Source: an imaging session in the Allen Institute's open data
# One familiar picture in eight lifts a whole patch of VIP interneurons

A mouse watched eight familiar photographs flash by for an hour, with nothing to earn. During seven of them, the VIP interneurons in one patch of her primary visual cortex stayed close to silent unless she stirred or a flash went missing. During the eighth, the population came on and stayed on until the picture was replaced. Twenty of 24 cells had this same favourite, and on average it raised their activity about as much as running did.

Yet the cells did not respond to that picture in the ordinary sense. Their firing fell during each flash of it, as with the other pictures, and peaked on the blank screen between flashes. What these interneurons did in the gaps depended on what the cortex had just seen.

## The circuit and the experiment

VIP interneurons, named for the vasoactive intestinal peptide they express, are inhibitory cells that mainly inhibit other inhibitory cells. Their chief targets are somatostatin (SST) interneurons, which restrain the dendrites of pyramidal neurons and also inhibit VIP cells in return. When VIP cells gain the upper hand, pyramidal cells can be released from inhibition. Other work shows that VIP cells in visual cortex are recruited by locomotion (Pakan et al., eLife 2016) and favour faint stimuli over strong ones, the reverse of SST cells (Millman et al., eLife 2020). Familiar pictures suppress them, and they ramp up when an expected picture is omitted (Garrett et al., eLife 2020).

Here they were imaged with the calcium indicator GCaMP6f, 31 times a second, 175 µm deep in layer 2/3. The mouse, a 167-day-old female, was head-fixed on a running disc. She had been trained to report changes of picture and had met these eight in 15 earlier sessions. This was her first passive session with them, without rewards.

Each picture appeared for 250 ms, followed by 500 ms of grey, and repeated in a block lasting typically 9 seconds before another took over. The hour held 354 changes and 172 omitted flashes. Five minutes of grey screen came before and after it, and then ten repeats of a 30-second film. The mouse ran for 17% of the hour and was fully still for 60%. A trace of screen light reaching the detector confirmed the stimulus timing to within one imaging frame.

Of 40 candidate cells, 24 gave a usable signal during the pictures. Their activity is given in SD, each cell's own standard deviation over the hour, with zero at quiet rest. "Inferred firing" means calcium events detected in the fluorescence. Bands and error bars in the figures are standard errors.

## 1. The cells share one favourite picture

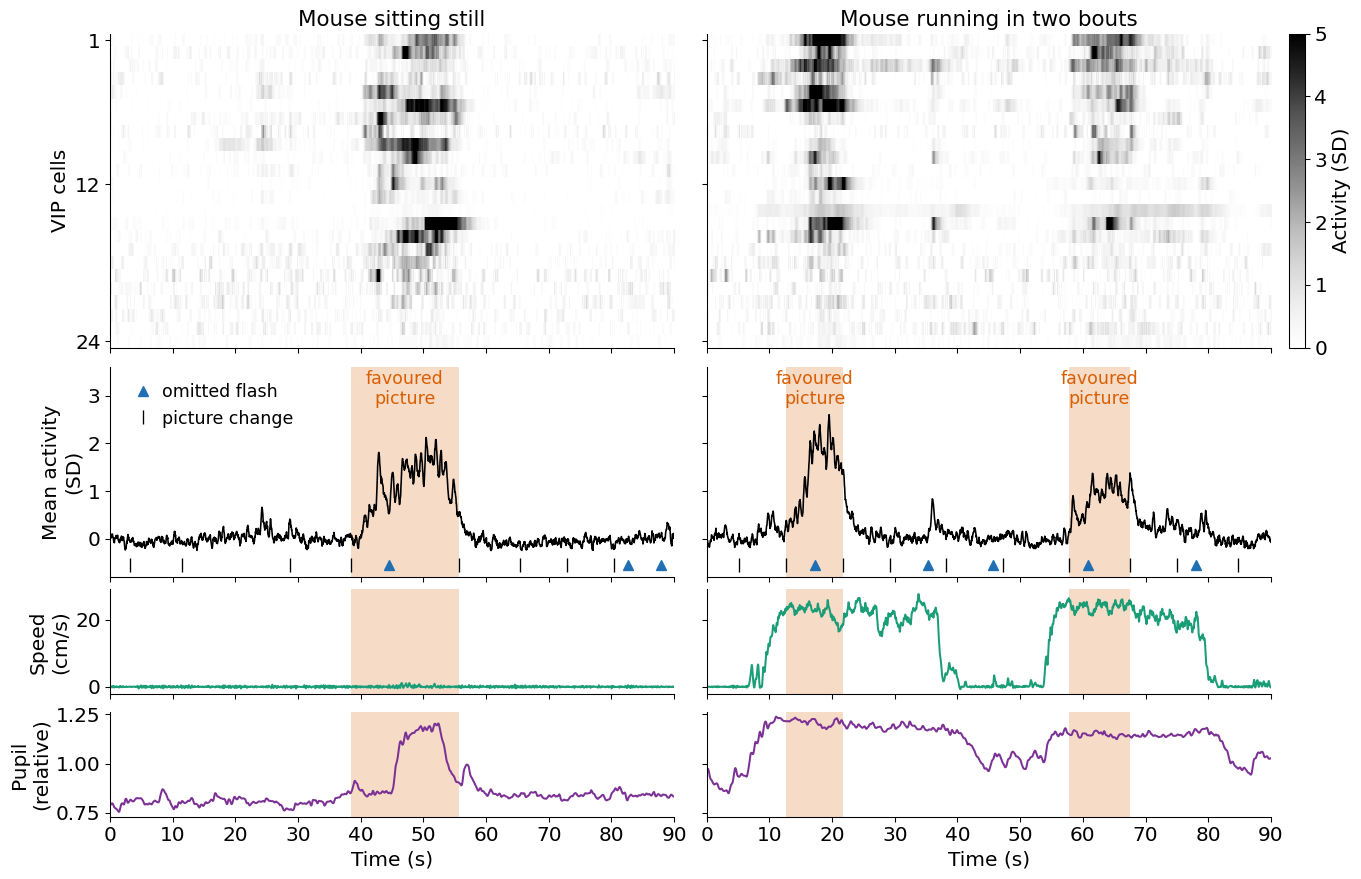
The figure shows two especially clear episodes. On the left the mouse sits still, and the cells come on during one block of the favoured picture (im062 in the Allen set), several seconds before her pupil widens. On the right she runs in two bouts with a wide pupil, and within each the cells still rise and fall with the picture.

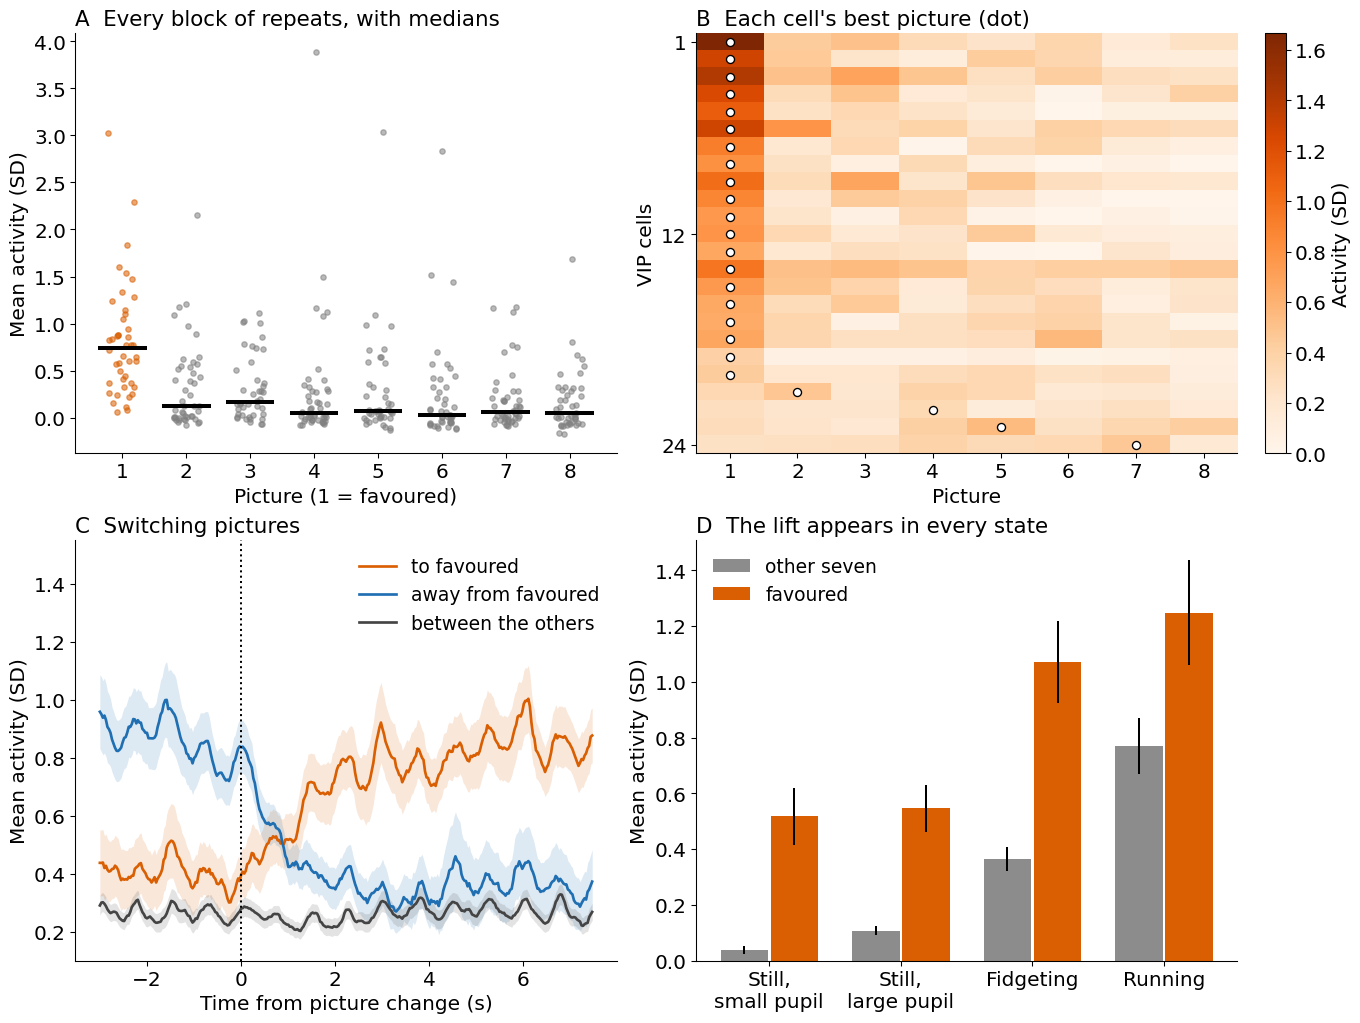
From the fourth flash of a block onward, the population averaged 0.81 SD across the 44 blocks of the favoured picture, against 0.25 SD across the 311 other blocks (panel A). The medians were 0.74 and 0.08. Inferred firing was 2.9 times higher. No picture stood out this far in any of 5,000 shuffles of the block labels, and the remaining seven differed little among themselves.

The favoured picture was best for 20 of the 24 cells (panel B), and 18 chose it separately in both halves of the hour. They did not all answer every time: about ten cells exceeded 0.5 SD in a typical block of it, against one with the other pictures. The lift was present in each quarter of the hour when the mouse was still.

Arousal does not explain it. The switch to this picture changed neither pupil size nor speed more than other switches did. In the still mouse with a small pupil, the cells sat at 0.52 SD with the favoured picture and 0.04 with the others. During running the figures were 1.25 and 0.77 (panel D), although in that smaller sample one other picture averaged slightly higher than the favourite. Allowing for running, pupil, gaze, brain movement and time in the session left a lift of 0.45 SD. The fractional brightening was seven times larger in the cells than in the surrounding tissue, so it was not background glow.

Such agreement suggests a common cause acting on the whole patch. Given the known contrast preferences of VIP and SST cells, a plausible guess is that this picture has little contrast in the part of the visual field that the patch serves. It would then recruit little SST inhibition while still supplying some excitation. The pictures were not available for inspection, so this is untested, and another patch might favour another picture.

## 2. The lift builds over flashes and is greatest between them

The cells took about three flashes to reach their raised level (panel C above). Relative to the end of the previous block, they gained 0.07 SD during the first flash and its gap, 0.19 during the second and 0.36 during the third, and about 0.5 by the eighth to tenth. They showed no sign of tiring of the picture. When it was replaced, most of the lift was gone in about two seconds.

Some of this slowness may be calcium accumulating in the cells. Inferred firing was already raised in the first cycle, grew less cleanly than fluorescence, and dropped within the first cycle of the next picture. A real build-up would nevertheless fit other work, in which VIP cells grow more active over the course of a sustained stimulus (Heintz et al., Nature Communications 2022).

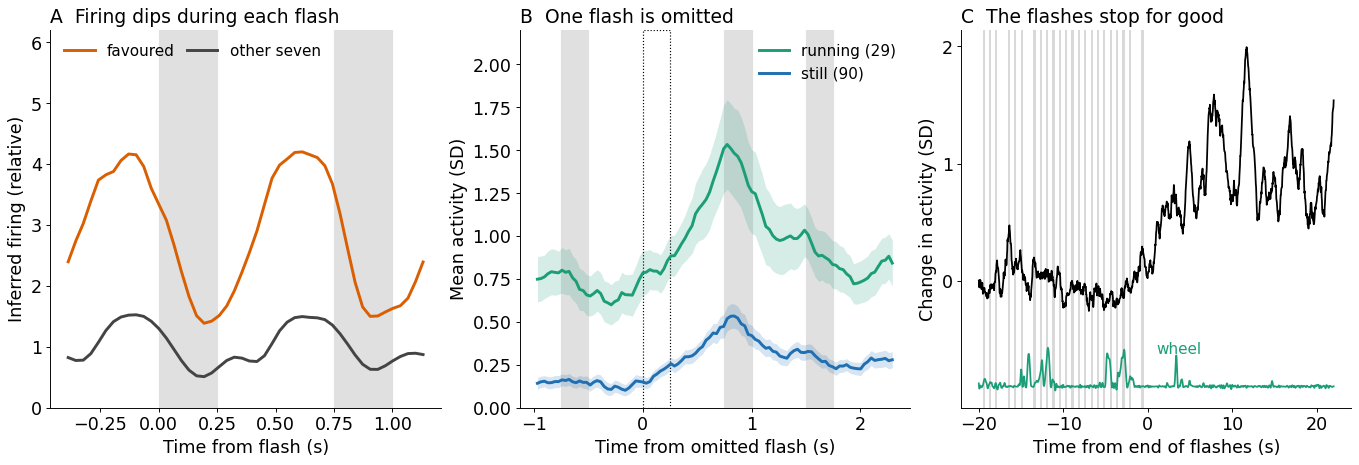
Within each cycle, the cells fired least in the second half of the flash and most in the last quarter-second of grey (panel A). Pooled over cells, peak firing was nearly three times the trough, both for the favoured picture and for the others. The favoured picture therefore scaled up the whole rhythm without changing its phase. Across all pictures, 19 of the 24 cells followed this rhythm reliably.

A change of picture, the event the mouse had been trained to report, mattered little in itself. Changes among the seven ordinary pictures added only 0.03 SD in the first half-second, with a detectable increase in three cells.

Two influences thus seem to act on these cells. A fast one, probably local inhibition, arrives with every flash. A slower one depends on which picture is being shown and carries across the gaps.

## 3. The typical omission ramp depends on what came before

When a flash was omitted, 23 of the 24 cells kept climbing through the lengthened gap, by 0.41 SD on average. The population peaked 0.8 seconds after the flash was due, about 60 ms into the next picture, and then fell with a time constant of about 0.35 seconds. This is the standard result, and it needed neither reward nor movement.

The cells climbed together. The 17 strongest responders reached half their peak between 0.42 and 0.61 seconds, and their order did not repeat from one half of the omissions to the other. Nothing suggested a sequence of cells marking out time.

As a report that something was missing, the ramp was unreliable. Only 41% of omissions produced a rise larger than that seen in 95% of ordinary cycles, and the largest tenth supplied 43% of the summed response. The ramp was twice as large during running as during stillness, 0.66 against 0.32 SD (panel B above).

Its typical size also depended on the picture being repeated. The median ramp was 0.45 SD within blocks of the favoured picture, 0.48 for one other picture, and near zero for a third. These three behaved alike in both halves of the hour, and the dependence survived allowance for running and pupil (p = 0.02). The means did not differ reliably, however: with only 11 to 26 omissions per picture, two huge ramps during running brought the third picture's mean almost level with the favourite's.

The screen is the same grey in every omission, so a pure signal that a flash is overdue has no obvious reason to vary in this way. Recovery from the preceding picture does. Electrical recordings in the same task likewise found that cortical firing ramps straight through the moment of omission, apparently as an after-effect of the last image (Nitzan and Buzsáki, Science Advances 2025). But the picture just seen was also the one expected, and the interval never varied, so this session cannot rule out expectation.

## 4. When the flashes stopped, the cells came on and stayed on

The end of the hour was in effect an omission that never ended (panel C above). The population rose by 0.5 SD within two seconds of the first missing flash and by 0.95 SD after four to eight seconds. Over the first 20 seconds, 22 of the 24 cells were above their previous level, while the disc (green trace) barely moved and the pupil shrank by about 8%. Irregular bursts continued for more than a minute, by which time the mouse was also running. This happened only once, but fewer than 1% of similarly quiet stretches in the hour held so large a step.

The flash train had apparently been holding the cells down, and a single omission gives them time to recover only part of the way. In the still mouse, the level on this final grey screen was 0.83 SD above that for the ordinary pictures. The favoured picture, over the preceding minutes, gave a similar 0.85.

The grey screen at the start of the session pointed the same way, less strongly. In the still mouse the cells averaged about 0.5 SD on that grey, 0.23 during the first minutes of ordinary pictures and 0.56 during the favoured one. Sixteen were more active on grey than with the ordinary pictures, although a few supplied most of the difference and their brightness was drifting.

One reading is that the favoured picture is simply the one that fails to suppress, leaving the cells near their level on a blank screen. That cannot be the whole story, since each flash of it still cut their firing and its omission ramp was no smaller. It may add excitation as well as spare inhibition.

## 5. Movement and arousal are the largest influence, especially early on

For all the effect of one picture, the animal's state explained more. Running, pupil and eye movements together predicted 31% of the cycle-to-cycle variance of the population in held-out stretches of the hour. Picture identity predicted 6%, nearly all of it independent of behaviour, and omissions about 1%. Everything measured, taken together, predicted 39%.

That margin came largely from the first 20 minutes, when running added 1.4 SD. Afterwards it added only 0.3 SD, and state and picture predicted 26% and 19% of the variance. Fading of the signal is unlikely to be the whole cause, because the picture's lift in the still mouse meanwhile went from 0.3 to 0.5 SD. Perhaps the early bouts came with a stronger neuromodulatory drive.

Over the whole hour, picture and state roughly added, as they might if they reached the cells by separate routes. The favoured picture contributed between 0.4 and 0.7 SD whether the mouse was still, fidgeting or running, while running contributed about 0.7 SD over quiet rest with either kind of picture.

The cells showed no clear tuning to speed. They seemed to prefer slow movement to fast running, 1.03 against 0.53 SD. But fast running came mostly late in the hour, and within the same two-minute stretches the difference was only 0.02 SD.

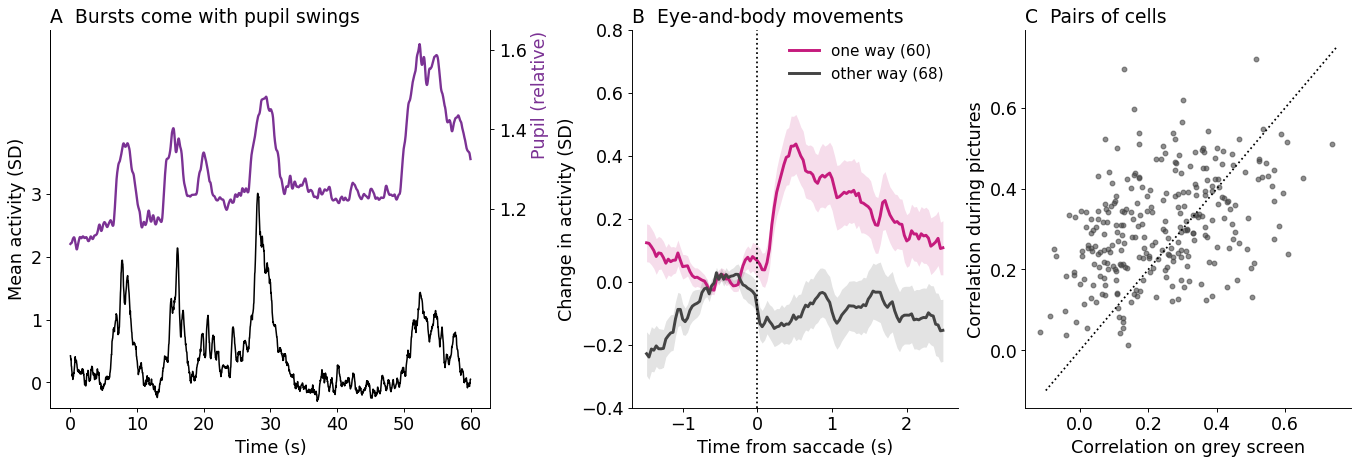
In the still mouse, the population tracked swings of the pupil lasting a few seconds, with a correlation of 0.44 where chance gave less than 0.08. The pupil lagged by about half a second. A wide pupil was not always enough. In the episode in panel A, the pupil rested for about 15 seconds at 1.24 times its median diameter, wider than its average during running. The cells stayed at their floor throughout that plateau, although they burst with the brief dilations on either side.

Brief dilations are known to accompany bursts in noradrenergic axons in cortex, and longer ones to accompany cholinergic activity (Reimer et al., Nature Communications 2016). A brief neuromodulatory input shared by pupil and cortex is a plausible source of these VIP bursts, though neither transmitters nor facial movements were measured.

## 6. The cells burst with one kind of eye-and-body movement

The mouse made 128 clear horizontal saccades during the pictures. After the 60 in one direction, the population rose by 0.36 SD, peaking at about half a second. Around the 68 in the other direction it rose beforehand and then fell by 0.11 SD (panel B above). Fourteen cells distinguished the two reliably. The asymmetry recurred on the grey screen, at +0.45 and −0.19 SD, so it did not require a picture sweeping across the retina.

Visual cortex is known to receive a non-visual, direction-specific saccade signal from the pulvinar nucleus of the thalamus (Miura and Scanziani, Nature 2022). That is a tempting explanation, but the evidence here does not single it out. The disc moved around 88% of saccades. The effective direction came with a larger push on the disc, and the two directions displaced the brain in opposite ways, by about a micrometre.

About two-thirds of the difference survived allowance for the disc and the preceding activity. It became undetectable once brain displacement was included, but displacement followed direction too closely (r = 0.78) to separate them. The cells may respond to the saccade or to a whole orienting effort, and tissue movement may contribute.

## 7. The cells fluctuate together without a stimulus, but are not copies

On the opening grey screen, 95% of cell pairs were positively correlated. The mean correlation was 0.24, compared with 0.31 during the pictures. It was still 0.18 after allowing for pupil, running and brain movement, so most of the shared fluctuation had a source that these measures missed.

Pairs that were closely coupled on grey tended to be closely coupled during the pictures (r = 0.42, panel C above). This held after allowing for some cells being better coupled to all the others (r = 0.39). Distance mattered modestly: pairs within 100 µm averaged 0.34, and pairs more than 250 µm apart averaged 0.26. The pictures seem to act on a network whose partnerships are already present, probably set by shared inputs or by connections among the VIP cells.

The film showed the limit of this unity. Twenty-three cells were locked to it above chance, mostly weakly, with a median correlation between repeats of 0.09 and a best of 0.46. But they largely preferred different moments. A cell's average response matched its own response on the other repeats at a median of 0.28, and other cells' responses at only 0.08. These interneurons have individual visual preferences, which the eight flashed pictures largely concealed.

## What this session suggests

In this patch, VIP activity reflected the animal's movement and arousal, the time since the last flash, and which picture had been shown over the last few seconds. If VIP cells disinhibit their neighbours here as they do elsewhere, pyramidal cells would meet each flash of the favoured picture with less dendritic inhibition than they meet the other seven. That is a prediction, since neither SST nor pyramidal cells were recorded.

This is one imaging plane in one mouse, and the recording was imperfect. The field drifted, and its centre dimmed during the hour and recovered abruptly 104 seconds into the final grey period, almost certainly for optical reasons. A slow change in one response therefore means little on its own. The rise at the end of the flashes came before that jump. The picture preference rests on interleaved blocks, and it was shared by all 13 of the cells that kept a clear signal throughout.

